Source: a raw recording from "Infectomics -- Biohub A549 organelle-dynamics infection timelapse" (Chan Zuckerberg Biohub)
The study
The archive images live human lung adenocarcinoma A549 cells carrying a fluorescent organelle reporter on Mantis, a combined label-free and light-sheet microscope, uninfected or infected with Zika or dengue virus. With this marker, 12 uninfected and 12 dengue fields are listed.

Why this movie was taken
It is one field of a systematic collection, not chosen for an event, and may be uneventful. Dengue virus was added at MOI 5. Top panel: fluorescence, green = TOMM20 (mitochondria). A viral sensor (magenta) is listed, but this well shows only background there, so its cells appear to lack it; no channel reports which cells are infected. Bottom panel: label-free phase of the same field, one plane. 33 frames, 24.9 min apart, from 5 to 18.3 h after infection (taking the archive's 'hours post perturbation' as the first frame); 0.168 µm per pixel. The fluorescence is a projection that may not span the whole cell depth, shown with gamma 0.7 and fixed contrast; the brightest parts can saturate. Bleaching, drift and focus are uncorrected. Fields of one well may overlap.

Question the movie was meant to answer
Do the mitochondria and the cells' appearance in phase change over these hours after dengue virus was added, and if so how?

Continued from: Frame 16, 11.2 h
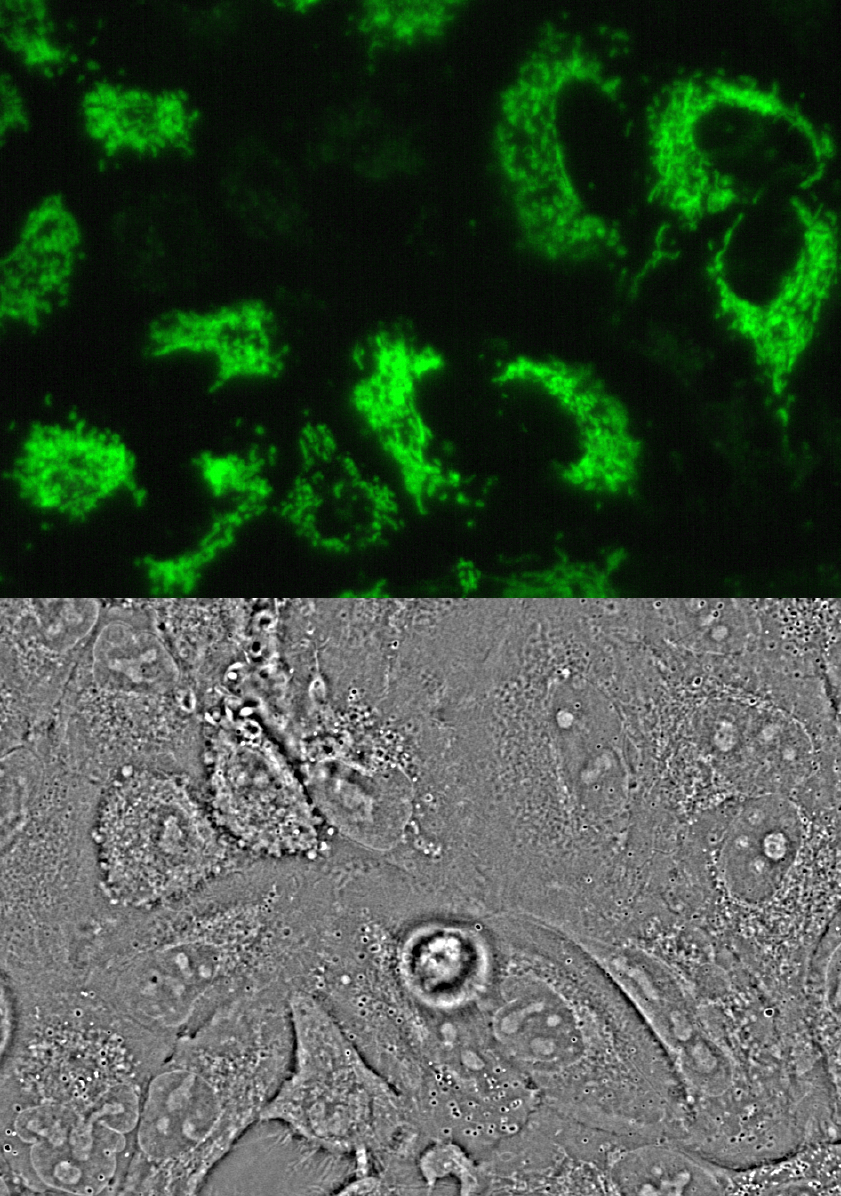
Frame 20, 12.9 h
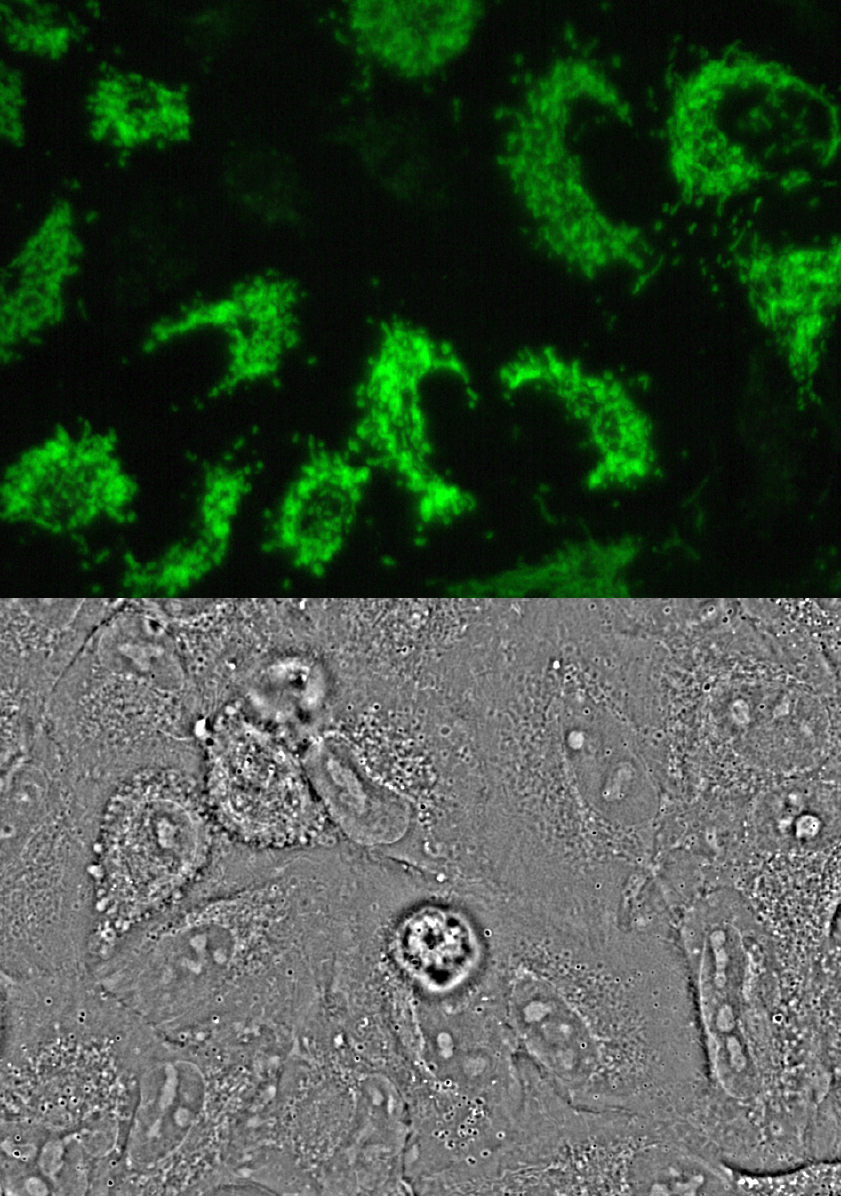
The contracting cell at the lower margin respread without dividing: it was flat again by 11.7 h, with a nuclear outline and several nucleoli and with no metaphase plate or paired daughters seen. This argues against mitosis; a brief actomyosin contraction or partial loss of adhesion, followed by respreading, fits. Its TOMM20-labelled mitochondria went from scattered rods to an arch, then drew into a compact oval ring around the nucleus, so their earlier scattering was reversible.

The blebbed remnant at the upper margin has lost most of its loose vesicles and gathered into one blurred, rounded body against its beaded neighbours, as a corpse might before detaching. The vacuolated cell is round again, with more distinct vacuoles.

In the upper right, the cup has collapsed into a wedge beside a nucleus now hard to outline near a refractile body, perhaps a stressed cell. Detached short pieces lie between these networks and around several others. Fission or retracting tubules could leave them, but most networks remain dense and perinuclear, so dengue-driven fragmentation is not established.

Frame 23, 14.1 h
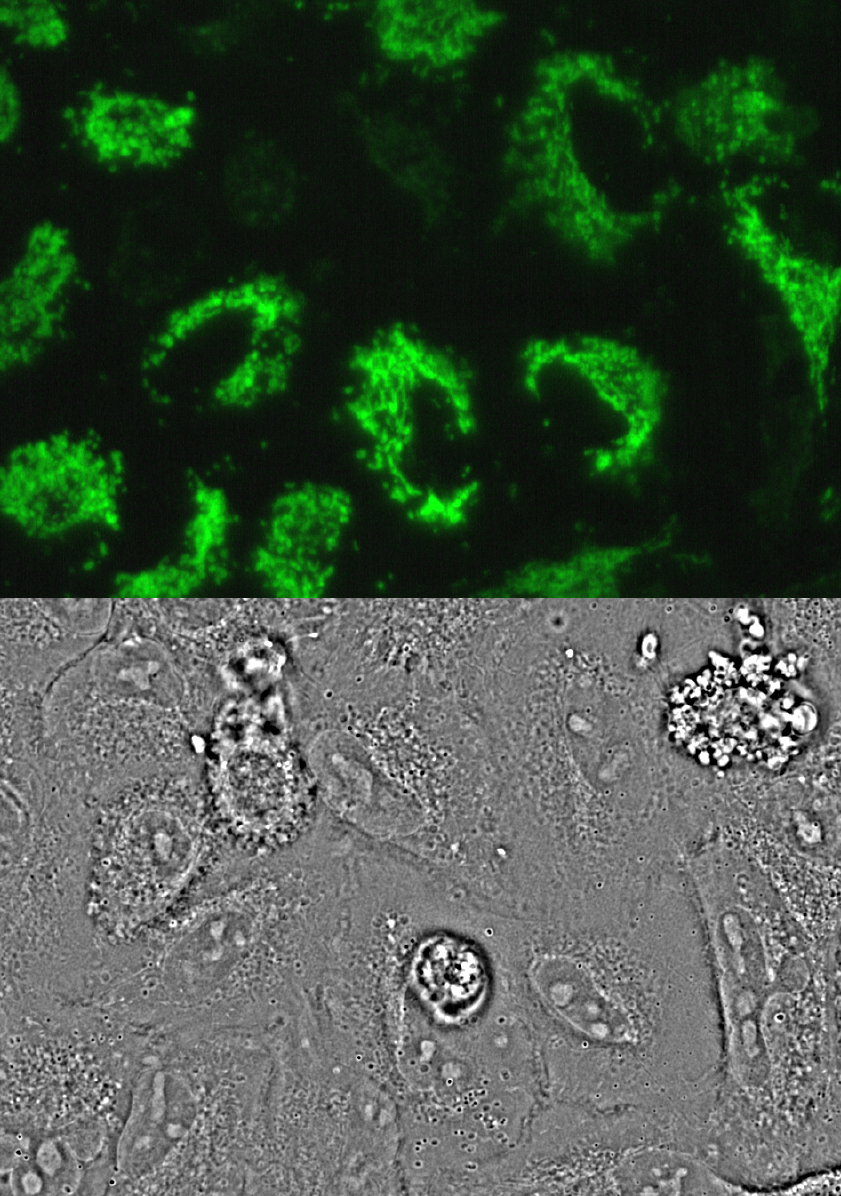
The cell at the upper right has died abruptly, most likely by apoptosis. At 13.3 h it was still flat, with a nucleus, nucleoli and a nearly closed mitochondrial ring; by 13.7 h it had erupted into large blebs and its TOMM20-labelled network had broken into scattered short pieces and loops. By 14.1 h it had contracted into a tight cluster of small blebs, its mitochondria a dim, blurred mass, partly because the body now rises out of focus. In other cells, outer-membrane permeabilization accompanies DRP1-driven fragmentation, and caspase-activated ROCK drives blebbing. Fragmentation here therefore probably belongs to death itself; dengue as its trigger is unproven.

The neighbour I suspected of stress did not die: it remains flat, its wedge now drawn into a long band. The upper beaded cell has shrunk beneath or beside the old remnant and may be failing.

Among survivors, the central crescent's lower end separated at 13.7 h and was linked again by a thin tubule at 14.1 h, so its remodelling remains reversible.

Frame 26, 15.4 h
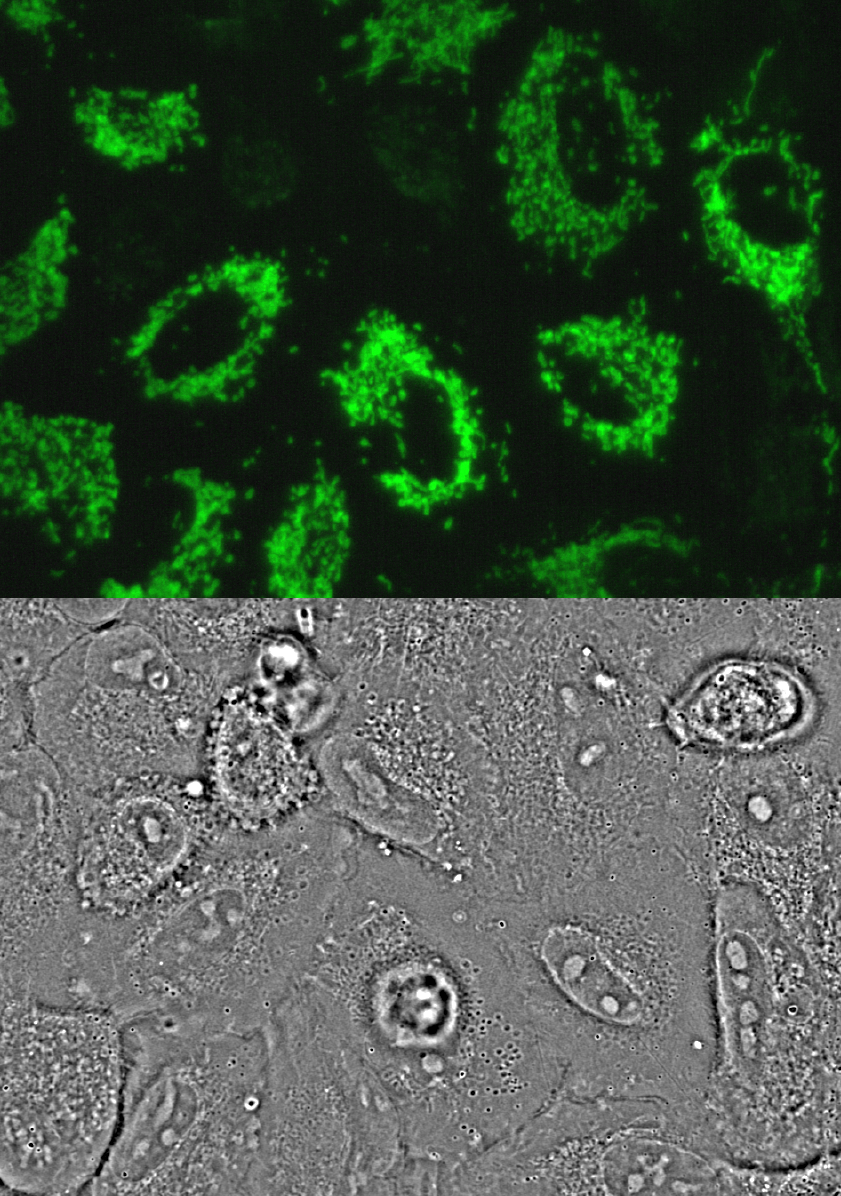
Several surviving cells have redistributed mitochondria around their nuclei. The central crescent closed into a ring by 14.6 h, then opened on its other flank by 15.4 h, while its right-hand neighbour and the upper-right survivor went from crescent or band to near-rings. Short rods are more distinct in many cells, but sharper focus contributes and long strands persist, so this is at most a hint of shared fragmentation, not a dengue effect.

The dying upper-right cell lost its blebs, compacting by 15.0 h into a smooth, refractile oval by 15.4 h, and its TOMM20 signal has disappeared. Secondary necrosis could explain both, though its mitochondria may also lie out of focus.

At the lower left, a flat cell abruptly gained a steep, straight edge, its nucleus became obscured and short mitochondria now fill it to that edge. Early mitotic rounding or contraction could do this; an earlier contraction reversed. The beaded pair survives, so the upper cell's failure remains unconfirmed.

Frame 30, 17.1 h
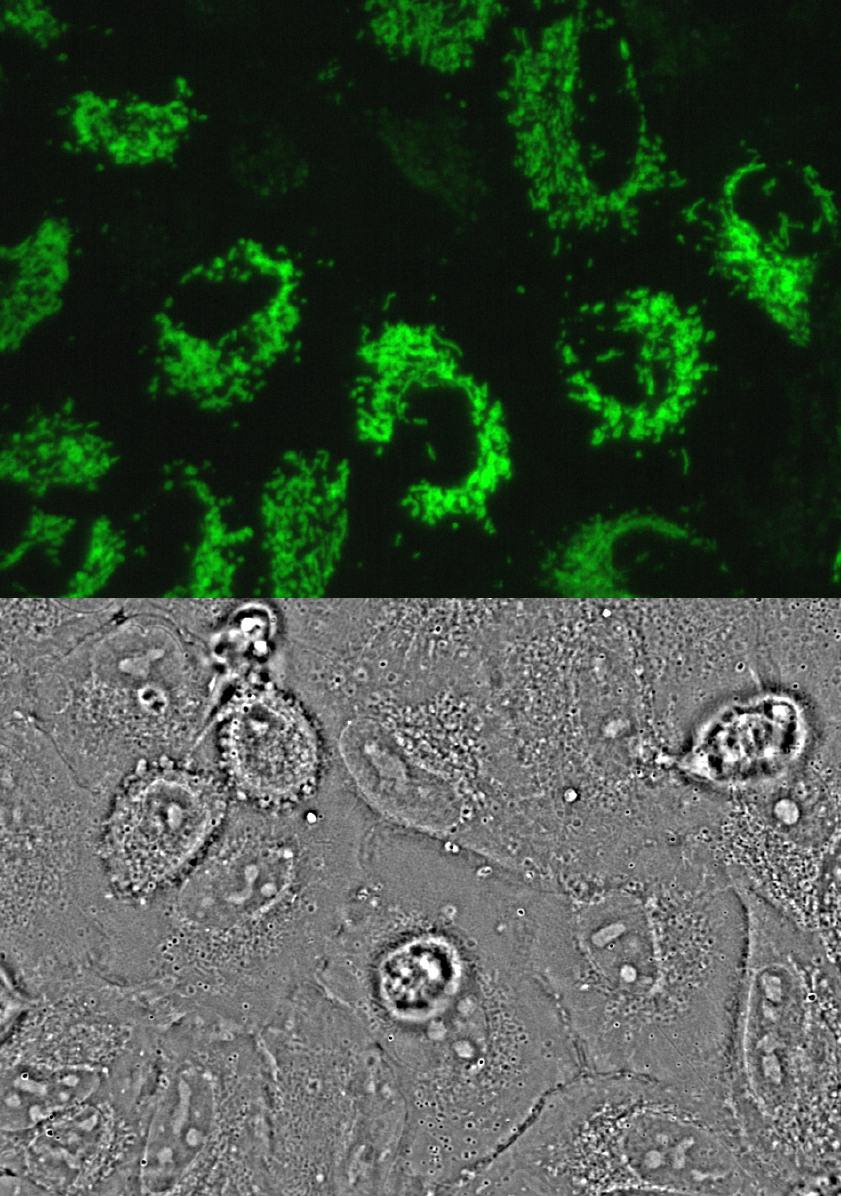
The flat cell at the lower left was entering mitosis. It rounded into a smooth sphere by 15.8 h, became two daughters by 16.2 h and was flat again by 16.6 h. Two adjacent nuclei with nucleoli are clear by 17.1 h, indicating nuclear re-formation. The daughters' TOMM20-labelled mitochondria went from scattered short pieces to a patch and arches around these nuclei, probably redistributing along rebuilt interphase microtubules. This third completed division shows that cycling continues late, though infection status is unknown.

Interphase networks remain mobile. The central one stays a wide C around its nucleus, its left-hand neighbour has gathered mitochondria on one side, and the upper-right survivor has lost its outer strands and gone from ring to funnel. Slender tubules are now clear in several cells, partly through focus, which weakens the earlier hint of fragmentation.

The upper beaded cell shows a distinct nucleus, making its suspected failure less likely. The dead oval has shrunk slightly, trailing debris, with no recovery of TOMM20 signal.

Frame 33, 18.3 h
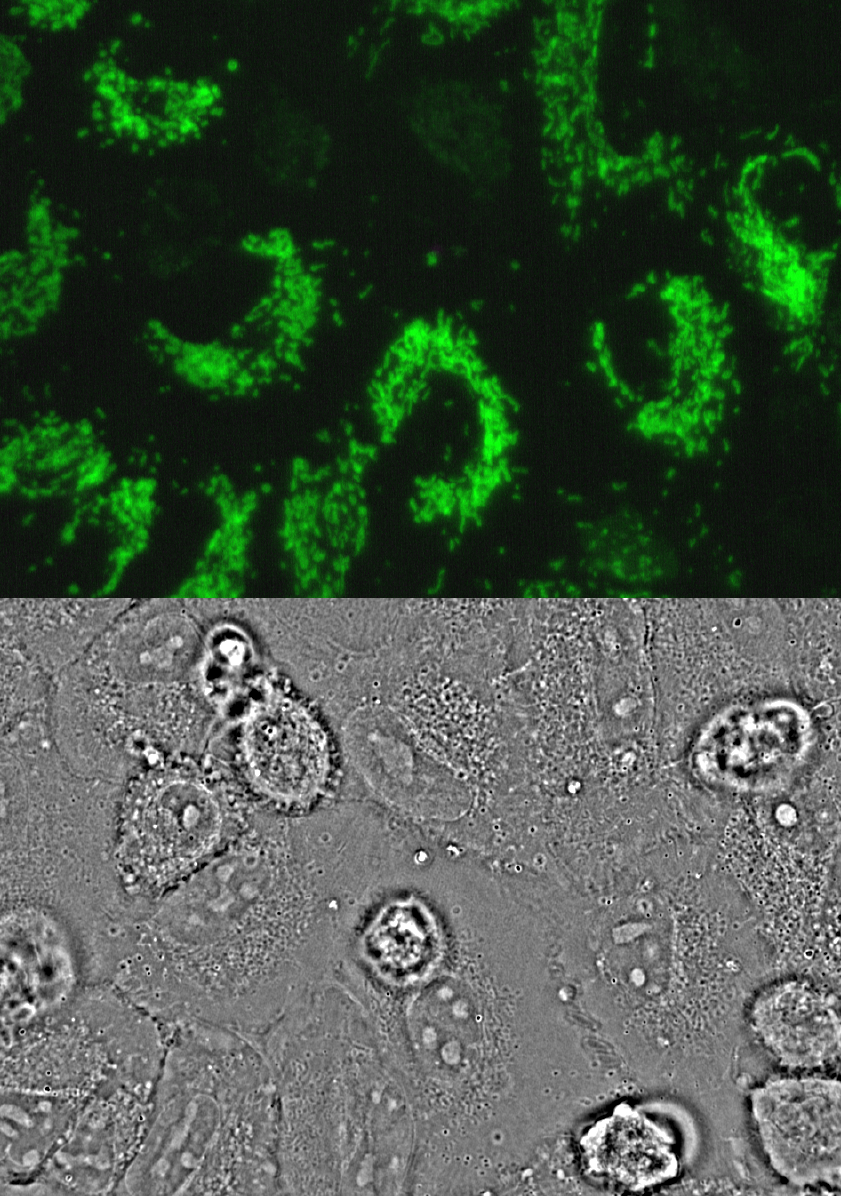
A flat cell at the lower margin has died, most likely by apoptosis. At 17.1 h it had a nucleus, nucleoli and a mitochondrial arch. By 17.5 h it was a sphere covered in small blebs with a shrunken TOMM20 patch, and by 18.3 h an angular, refractile body with one large bleb and dim, scattered mitochondrial pieces. As in the upper-right death, visible collapse took one frame interval, with no clear fragmentation beforehand. Late deaths could reflect dengue: three uninfected fields followed over the same hours showed divisions but no such blebbing collapse, whereas another dengue field of this well had three, from 15.0 h on. With few cells, one well on each side and no infection readout, this stays a guess.

Meanwhile, a nearly reporter-dark cell at the right margin divided: it was a sphere with chromosome-like bands across its middle at 17.9 h and two apposed daughters by 18.3 h, the fourth completed division. A cell at the left margin has also rounded, but coarsely vesicled and blebbed rather than smooth, so death is likelier than mitosis.

Survivors keep repositioning mitochondria: the left-hand neighbour's ring opened into a crescent, and the right-hand one cleared its nuclear region, leaving a thin flanking strand. Rods and tubules still coexist, so over 13 h this field shows remodelling cell by cell and scattered deaths, but no shared mitochondrial shift.

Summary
A549 cells keep TOMM20-labelled mitochondria in perinuclear networks that fission, fusion and microtubule transport probably reshape. Throughout the movie, crescents opened, closed and changed sides around nuclei, such as the central network, which went from a crescent at 14.1 h to a ring by 14.6 h and a wide C at 17.1 h. Rods and tubules coexisted from 5.0 to 18.3 h.

Four cells divided (5.4–5.8, 6.7–7.1, 15.8–16.2 and 17.9–18.3 h). In the three whose mitochondria could be followed, the network became short pieces and then re-formed around daughter nuclei, as expected of CDK1-driven fission and later refusion.

Three cells probably died by apoptosis, with blebbing and collapse from 9.2 h (upper margin), 13.7 h (upper right) and 17.5 h (lower margin). A small vacuolated cell stayed refractile throughout, its fate unsettled, and a cell at the left margin stayed round from 5.0 to at least 12.1 h, too long for an ordinary mitosis. A contraction at 11.2 h reversed by 11.7 h. The last rounded cell, also at the left margin, was coarsely blebbed and probably dying at 18.3 h.

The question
Partly. Mitochondria and phase appearance change, but no dengue-specific mitochondrial change is evident. Survivors reposition mitochondria individually, without a sustained shared shift to fragments or elongated networks. The average length-to-width ratio of the resolved pieces slipped only from 1.73 (5.0–7.9 h) to 1.69 (15.0–18.3 h), and three uninfected fields slipped equally (1.75 to 1.70), so this slight shortening is not evidence of infection; focus also affects it, and a modest effect cannot be excluded. In phase, most cells stay flat with nucleoli, while a few divide, contract or die.

The deaths are the better candidate for an effect. Another dengue field of this well had three similar blebbing deaths from 15.0 h, and the three uninfected fields had none, although they divided. Cells are few, each condition is one well, and no sensor shows which cells are infected, so cause is unproven. In other work at MOI 5 all A549 cells were infected by 28 h with little sign of death (PMC3966871), and impaired mitochondrial fusion was reported at 24 h at MOI 10 (PMC4696832), so this movie may end too early.

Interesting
1. Two reporter-bearing cells kept mitochondrial networks until the last frame before collapse (13.3 and 17.1 h). In the other dengue field two more did, one keeping a continuous ring even in its first blebbing frame. Fragmentation may accompany or follow blebbing rather than precede it for long. I am moderately sure of the order, but 25 min sampling could hide earlier steps. One-minute imaging with a caspase-3 reporter and a membrane-potential dye, with and without DRP1 inhibition and dengue, would test it.

2. Two adjacent, nearly reporter-dark cells stayed beaded for about 12 h while keeping nuclei, whereas a daughter's beading cleared within about two hours. An uninfected cell also stayed beaded for over four hours after rounding up, so beading does not require dengue. They could have sustained cortical contractility, weak adhesion or a distinct clonal state. The persistence is clear, its cause unknown. ROCK inhibition, actin imaging and later viral-antigen staining would separate these.

3. The small vacuolated cell stayed refractile but changed shape and crossed its neighbours. It could be a living, poorly attached cell or a corpse carried passively. I am unsure which. Annexin V and propidium iodide, plus an actin reporter, would show whether it is alive and generating force.

